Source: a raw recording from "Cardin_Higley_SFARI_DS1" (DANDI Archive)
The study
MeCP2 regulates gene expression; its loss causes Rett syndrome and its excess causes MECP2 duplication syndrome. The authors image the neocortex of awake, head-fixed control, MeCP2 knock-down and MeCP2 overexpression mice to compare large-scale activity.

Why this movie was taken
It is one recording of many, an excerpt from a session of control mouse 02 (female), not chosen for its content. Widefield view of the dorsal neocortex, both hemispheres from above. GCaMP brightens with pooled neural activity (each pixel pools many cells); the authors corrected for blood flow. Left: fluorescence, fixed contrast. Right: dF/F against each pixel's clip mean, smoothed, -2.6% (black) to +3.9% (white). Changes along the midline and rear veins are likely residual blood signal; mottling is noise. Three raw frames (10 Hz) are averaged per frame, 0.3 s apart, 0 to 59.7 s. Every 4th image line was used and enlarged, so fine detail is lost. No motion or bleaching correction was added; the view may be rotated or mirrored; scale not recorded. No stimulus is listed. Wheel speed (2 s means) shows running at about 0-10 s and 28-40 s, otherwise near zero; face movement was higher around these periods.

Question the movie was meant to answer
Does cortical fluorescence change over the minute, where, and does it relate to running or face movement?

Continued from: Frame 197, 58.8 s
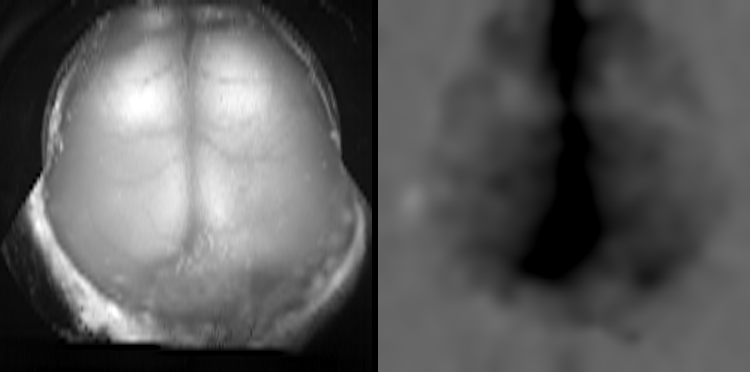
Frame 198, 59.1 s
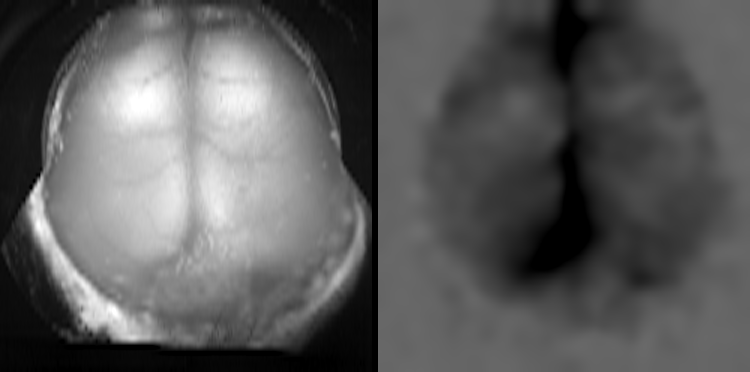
The still mouse's cortex stays in its widespread low, with only a small redistribution: in both hemispheres, tissue beside the central midline eases slightly toward its clip mean while frontolateral cortex sinks a little further. The paired frontal patches, probably motor cortex, persist faintly but remain below their mean, so their return at 58.8 s has not grown into a frontal activation. Weak, fluctuating local drive could maintain them, but differences this small are close to the usual variation between neighbouring frames.

The sinus narrows and leaves saturation along its central stretch, and the rear venous band also shrinks, so the medial easing is probably at least partly a residual blood-volume change or slight brain shift rather than renewed firing. The lateral decrease runs opposite to this venous change, so one shared blood or brightness shift cannot account for both. About 19 s after running stopped, no cortical area has clearly re-entered an active state.

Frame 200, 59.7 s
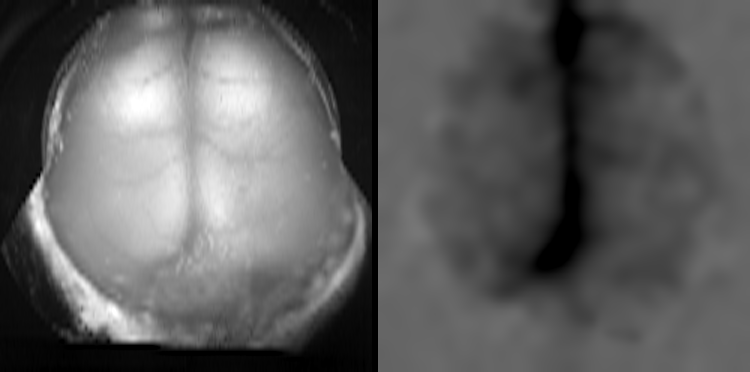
The still mouse's central and posterior cortex makes one more brief rise out of its low and loses most of it within 0.3 s. At 59.4 s, tissue on both sides of the midline, probably sensorimotor, parietal, retrosplenial and medial visual cortex, reaches up to about 0.5% above its clip mean, a rise of about 1.5-2.5% from the low, while frontal cortex stays below. By 59.7 s both hemispheres are below their mean again, though medially less deeply than at 59.1 s, and the paired frontal patches no longer stand out.

This repeats the areas of the 50.7 s event but is weaker and shorter. A small synchronous volley could start it, and the 20-40% of the rise that remains after one frame is like the fading at 24.0 s and compatible with GCaMP decay. The sinus and rear veins change in step, so blood signal probably contributes; the brain shows no measurable sideways shift.

Over the minute, broad elevation accompanied both runs and lows followed both, so cortical state tracked running loosely. Face movement was high in both runs too, but it stayed high after the second stop while the cortex sank. Brief transients at rest show that running is not required; single twitches are lost in 2 s means, so their trigger remains open.

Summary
The dorsal neocortex is a set of connected motor, sensory and association areas. When neurons fire, calcium enters and GCaMP brightens; shared callosal, thalamic and neuromodulatory input can make the hemispheres change together. During the first run, central and posterior cortex stayed about 1-3.8% above its clip mean, with quick swings peaking at 3.0 and 7.8 s, and fell by about half as the mouse slowed. It sank below its mean from about 11.7 s, while paired frontal patches, probably secondary motor cortex, pulsed above theirs (15.0, 18.3, 21.6, 27.3 s). A medial rise at 23.7 s mostly faded within 0.3-0.6 s. Broad elevation returned abruptly at 29.4 s, at or before the first steps of the second run, peaked at 30.6, 33.0 and 36.3 s, and relaxed between peaks. A second, more widespread low followed from 40.2 s, deepest at 42.9 s, interrupted by short rises at 50.7 and 59.4 s. Sinus and rear-vein signals usually changed in the same frames, so residual blood signal probably contributed, most near the midline; no sideways brain shift was measurable, though movement in depth is not excluded.

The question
The movie answers partly. Cortical fluorescence does change: mostly in central and posterior cortex of both hemispheres, with frontal areas sometimes diverging. Over 2 s means it follows running and face movement about equally well (correlation about 0.8 for each), but two bouts dominate these values and the two behaviours mostly occur together. They part in a few places. As speed fell from 22 to 7 cm/s with face movement high, cortex stayed level; when the mouse nearly stopped at 8-10 s, cortex fell while face movement stayed high; and at 40-42 s cortex sank below its mean although face movement was still high. So neither sets the level alone. The second rise argues against bleaching alone, although bleaching could deepen the late low. Order and cause cannot be established, and the resting transients (23.7, 50.7, 59.4 s) are too short to match to 2 s means. Another minute from the same mouse also shows a broad rise around running onset.

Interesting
1. Three resting transients (23.7, 50.7-51.0, 59.4 s) raised nearly the same medial and parietal areas, and the first jump into the second run (29.4 s) had much the same pattern. One network burst, perhaps a brief arousal, may either fade or lead into running. Their decay is compatible with GCaMP in cortex (half-decay about 140-510 ms, PMC4177405), and the rise spreads wider than vein-centred changes do, but the veins jump in the same frames. Confidence in a neural part is moderate for all three. In other work, calcium-independent GFP also brightens about 1% at locomotion onset (PMC12119086), so full-rate frames with a reference wavelength and face video would be the test. In 48 s of rest in the other minute from this mouse, no transient was as sharp.

2. Paired frontal patches intermittently escaped the lows (15.0, 18.3, 21.6, 27.3, 52.2-53.7 s), suggesting frontal drive partly independent of posterior cortex. They were strong when face movement was low, so sustained facial movement is an unlikely cause. I am moderately sure of the pattern, unsure of its cause. Correlating patch signals with whisker and face motion across sessions, or recording spikes there, would help.

3. Posterior cortex fell last at the end of both runs (10.2-10.8, 38.7-39.6 s), more strongly raised in one hemisphere each time. Lingering visual or arousal-linked input could cause this. Confidence is low, with two examples. Aligning many stops to precise wheel speed, pupil size and darkness trials would show whether it is reliable and visual.

